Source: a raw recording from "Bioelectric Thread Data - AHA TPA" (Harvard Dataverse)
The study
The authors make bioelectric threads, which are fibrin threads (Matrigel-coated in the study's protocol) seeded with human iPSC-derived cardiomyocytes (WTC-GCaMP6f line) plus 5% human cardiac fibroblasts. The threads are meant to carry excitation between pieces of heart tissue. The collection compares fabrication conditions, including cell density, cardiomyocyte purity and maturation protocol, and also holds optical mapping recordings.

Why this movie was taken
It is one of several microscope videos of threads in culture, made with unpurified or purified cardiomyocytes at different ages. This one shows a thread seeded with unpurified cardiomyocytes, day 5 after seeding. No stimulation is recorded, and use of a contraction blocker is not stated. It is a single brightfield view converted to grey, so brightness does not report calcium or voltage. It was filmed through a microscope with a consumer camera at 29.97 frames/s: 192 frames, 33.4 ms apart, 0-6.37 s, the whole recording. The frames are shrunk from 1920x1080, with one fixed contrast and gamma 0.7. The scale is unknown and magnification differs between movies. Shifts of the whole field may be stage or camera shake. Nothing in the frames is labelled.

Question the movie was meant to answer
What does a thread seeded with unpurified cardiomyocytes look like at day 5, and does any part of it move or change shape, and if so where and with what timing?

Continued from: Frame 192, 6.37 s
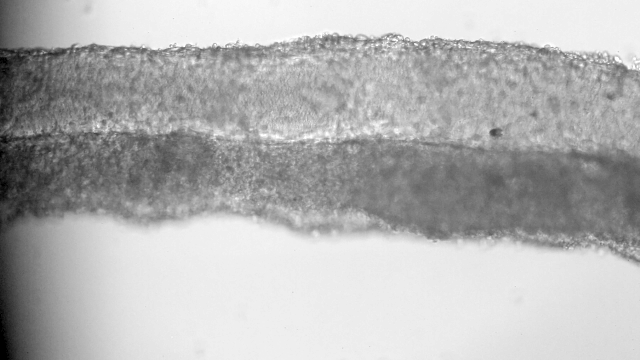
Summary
Cardiomyocytes in such a thread should fire, release calcium, shorten their sarcomeres and pass excitation through gap junctions, while fibrin, fibroblasts and probably other non-myocytes transmit or load the force. At day 5 this thread forms two mechanically linked bands, one paler and one denser. It creeps slowly until about 0.65 s, probably the tail of an earlier, unseen pull, then swings toward the paler band's free margin by about a quarter of its width. Tissue near the shaded edge leads and the rest catches up, until the thread turns at about 1.60 s. The return decays from the start and is nearly complete by 3.5-4.3 s. A second pull starts at about 4.32 s, turns near 5.27 s and is still recovering at 6.37 s. In both, the tissue converges lengthwise by about 0.6% and regains its spacing within about 0.9 s of the turn, while a third of the displacement remains. Slow spontaneous contraction fits best, within the segment or beyond it, but this is not proved, and a bow or roll could mimic the convergence.

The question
The movie answers this partly. The day 5 thread is a continuous, dense tissue cable with rounded cells along its margins (0.00 s). It clearly moves: 0.63 against 1.60 s, and 4.30 against 5.27 s, show the same sideways excursion twice. Onsets near 0.65 and 4.32 s and turns near 1.60 and 5.27 s give an interval of about 3.7 s. Movement is largest near the shaded edge early in each swing, then nearly uniform. The thread bends, probably rolls, and changes shape slightly: lengthwise convergence is greater in the two-thirds nearer the shaded edge (about 0.7%) than in the far third (about 0.35%), and the denser band narrows by 2-4%. Stage movement alone cannot deform tissue in this way. Whether sarcomeres here shorten, and whether excitation is conducted, remain unresolved, and two cycles do not establish a rhythm.

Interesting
1. The outward phase lasts over 0.9 s and the return over two seconds, slow for an iPSC-cardiomyocyte twitch, and one cycle per 3.7 s is slow beside the 0.84 beats per second reported for fibrin microthreads at day 7 (PMC6004416). Sister recordings also show pulses separated by rest, about 3 s apart in the unpurified day 3 thread, where neighbouring features stay still, and about 7.5 s apart in the purified day 5 thread. Such different intervals argue against one common outside rocker. I am confident of the timing and moderately so of a cardiac cause. GCaMP6f imaging alongside motion, with and without blebbistatin, would test it.

2. Shape recovers before position: at the same displacement, convergence is about 0.45% on the way out but under 0.2% on the way back. This suggests active tension followed by passive, viscous recovery. Also, far tissue slips toward the shaded edge more than near tissue does, the opposite of a plain lengthwise pull from there. I am confident of the measurement and unsure of its cause, since a bow in depth could contribute. Volumetric imaging or sarcomere-reporter myocytes would decide.

3. During each pull the mid-length seam blurs while the denser band's free margin sharpens, and near the shaded edge only the denser band narrows clearly, so the thread probably rolls, perhaps because myocytes or stiffness are unevenly distributed between the bands. Confidence is moderate for the roll and low for its cause. Staining for troponin T and vimentin after imaging would test this.

